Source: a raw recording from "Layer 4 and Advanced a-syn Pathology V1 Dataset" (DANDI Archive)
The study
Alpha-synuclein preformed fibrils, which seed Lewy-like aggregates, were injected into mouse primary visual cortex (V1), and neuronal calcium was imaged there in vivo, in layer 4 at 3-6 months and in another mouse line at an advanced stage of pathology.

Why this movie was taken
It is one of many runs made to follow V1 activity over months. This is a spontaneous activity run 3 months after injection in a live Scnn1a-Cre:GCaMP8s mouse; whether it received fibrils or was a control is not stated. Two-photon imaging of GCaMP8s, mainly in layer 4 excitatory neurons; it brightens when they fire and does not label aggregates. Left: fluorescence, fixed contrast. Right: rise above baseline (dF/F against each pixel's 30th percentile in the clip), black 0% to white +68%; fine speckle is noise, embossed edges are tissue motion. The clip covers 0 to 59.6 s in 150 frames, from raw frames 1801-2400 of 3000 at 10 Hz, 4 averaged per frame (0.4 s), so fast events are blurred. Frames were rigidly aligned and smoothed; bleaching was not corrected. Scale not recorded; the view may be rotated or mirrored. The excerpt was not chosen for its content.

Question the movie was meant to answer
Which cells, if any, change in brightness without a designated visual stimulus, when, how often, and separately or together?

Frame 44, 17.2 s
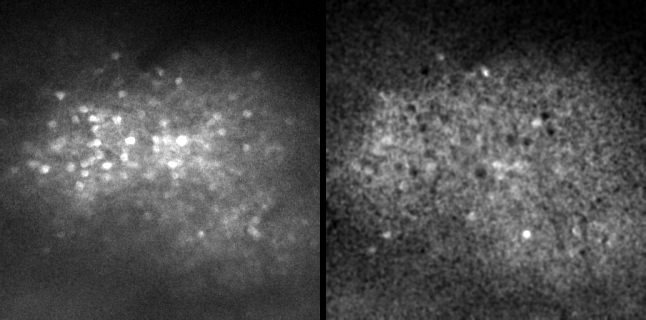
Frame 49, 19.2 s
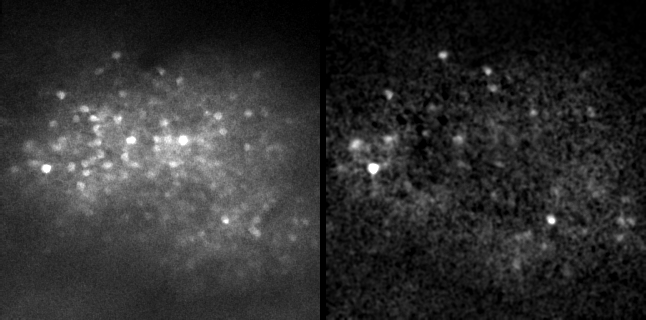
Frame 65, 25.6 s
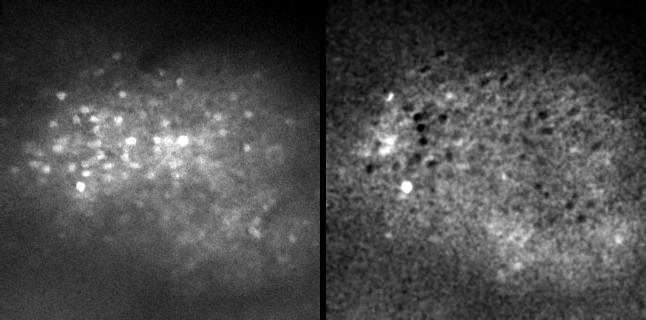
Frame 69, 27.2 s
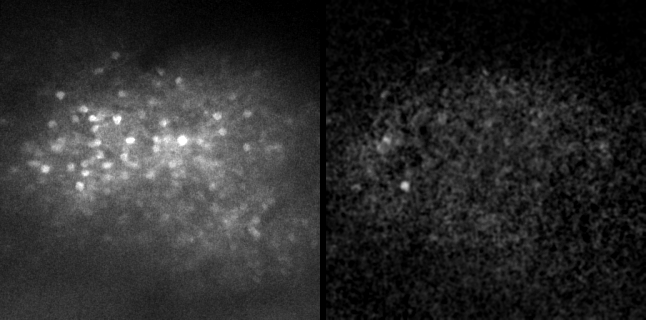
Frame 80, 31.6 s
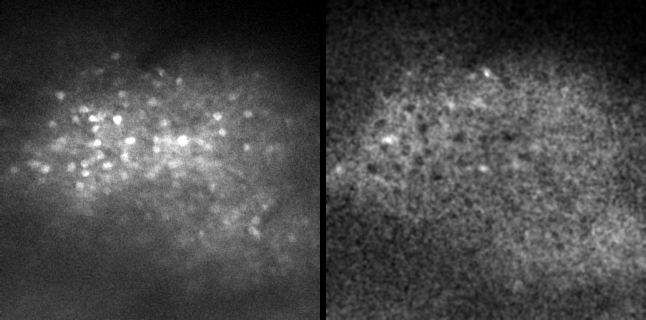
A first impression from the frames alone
Two kinds of haze: nearly uniform, and one with the same two distant hot spots. Seen: the haze is fairly even at 16.8 and 38.8 s. At 18.4, 25.6 and 40.8 s it contains bright diffuse zones at both the cluster's flank and the lower patch, with weaker tissue between. The lower zone also glows at 20.4, 23.6, 37.2 and 39.2 s. Inference: a general state-linked rise may be followed by stronger activity in two fixed domains sharing input, such as afferent axon territories or groups of out-of-focus cells. The notes report the lower glow but not its pairing with the flank or the uniform-to-patchy change within events.

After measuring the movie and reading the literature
One shared brain glow, no fixed pair shown
Hazy glow in this mouse's visual cortex rises and falls almost as one sheet; two distant patches both glow a little more than the rest in 8 of 16 bursts, as often as expected if each varied alone, and they do not pair in a recording of apparently the same field a month later.

What came out against the finding comes first. Two zones sharing an input should rise together more often than their separate rates predict, and should still do so later. Of 16 haze events, both rise over the field's tiles in 5, against 5.1 expected from their separate rates. In the same mouse a month later, in apparently the same field, their residuals oppose each other, r -0.40. The decisive tests, a z-stack, retinotopy and the full run, could not be made.

What is seen is real. With cell bodies masked, two independent sets of pixels give the same haze map, r 0.93 or more in all 19 frames checked. Both zones exceed the rest by 5% in 8 of 16 events, and exceed both reference zones in 5. The strongest is at 40.8 s, 1.36 and 1.47 times the rest.

Two kinds of haze were not found. Unevenness overlaps between frames called even (0.11, 0.14) and patchy (0.13, 0.14, 0.20), and the excess grows with haze level without two groups. One component explains 95% of the haze. An uneven gain on one sheet would look patchy chiefly when bright. Events become patchier later in 6 of 9, no better than chance.

Several results favour some pairing in this clip. After the global signal is removed, r is 0.23-0.27, at the 96th percentile of equally distant tile pairs; the event-level value is 0.53. The correlation does not rest on one event alone: removing 40.8 s halves it to 0.13, removing any other leaves 0.20-0.26. But it is -0.06 in the first half and +0.39 in the second, its bootstrap on the shared area includes zero, and both zones pass the global prediction in only 3 of 16 events. Zones picked by eye from these frames favour a positive result. The later movie may differ in depth, and a shared signal of 1% would have been missed there.

Imaging could have helped to make the pattern. A single plane adds out-of-focus light from above and below; averaging 4 frames (0.4 s) merges events that are not simultaneous; a 60 s excerpt gives few events; the 30th-percentile baseline converts uneven background into uneven gain. Lateral movement (below 0.8 px) does not explain it; axial movement is not excluded.

Cause and mechanism are untested; local out-of-focus cells or neurites are my inference. The claim covers one clip and one comparison movie of one mouse of unknown treatment, so nothing follows about synuclein. The nearest opened paper, PMC5519560, already describes coherent V1 neuropil with weaker heterogeneity in layer 2/3. What remains new is only the same behaviour in layer 4-targeted spontaneous haze.

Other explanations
(1) Two fixed domains sharing an input (about 7%). For: the in-clip correlations listed above. Against: r -0.06 in the first half, bootstrap on the shared area spans zero, -0.40 a month later, joint rate as expected by chance; 8.6% of equally distant tile pairs reach as many joint events. Untested: anatomy, retinotopy. 
(2) Co-recruitment of both zones only in this session or state (about 12%). For: event-level r 0.53; 40.4-41.6 s event (A and B residual z 1.3 and 1.2 event mean). Against: beyond-gain excess in both zones in only 3 of 16 events. 
(3) Even-then-patchy sequence within events (about 15%). For: hot-spot excess 0.031 on falls against 0.017 on rises; later patchier in 6 of 9 here and 8 of 11 at 4 months. Against: p 0.51 and 0.23; excess scales with haze level. 
(4) Axial movement or focus (about 5%): similarity to the quiet reference falls with haze (r -0.78), as added haze alone would do; not separable without a structural channel. 
(5) Dark-level or dF/F effect (below 5%): +/-20 units leaves r 0.18 and gains 1.02-1.19. 
(6) Haemodynamic shading: not testable, no control channel.

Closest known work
Nearest: PMC5519560 (opened). Same: V1 neuropil has a strong, coherent, nearly uniform modulation, correlation falls gently with distance, and is more heterogeneous in quiet wakefulness. Differs: layer 2/3, gratings and noise correlations, about 200 um; no paired zones. Left as new: only that layer 4-targeted spontaneous haze behaves likewise, an ordinary extension. PMC11888233 (opened): L2/3 cells under M2- interpatches show increased correlated variability at distant sites during visual stimulation; spontaneous correlation in the dark is greater among nearby M2+ patch cells. Same: spatial subnetworks in V1. Differs: L2/3 cells, modules spaced below 100 um, no haze zones. PMC8643497 (opened): more synchrony in layer 2/3 somatosensory cortex after fibrils; neuropil was corrected for, and the passages read do not analyse it. PMC11033472 (not opened): modular horizontal network in V1, anatomy. PMC5823956 (not opened): contamination of cell signals by out-of-focus neuropil and cells.

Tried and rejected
Per-frame uniform and gain models. Quadratic global model: A-B r 0.14. Tile-pair null at equal distance. Wider soma mask of 8 px: r 0.27, halves -0.17 and +0.46. Alternate lower flank: r 0.02-0.06, no pairing. Lags: both zones peak at lag 0; flank has a slower tail (positive lagged coefficients), not significance-tested. Signal injection and dark-level change. Event count, independence, leave-one-event-out and within-event order. Not run: NMF on the full run, z-stack, retinotopy, behaviour (not available); zones defined blind on one half and tested on the other.

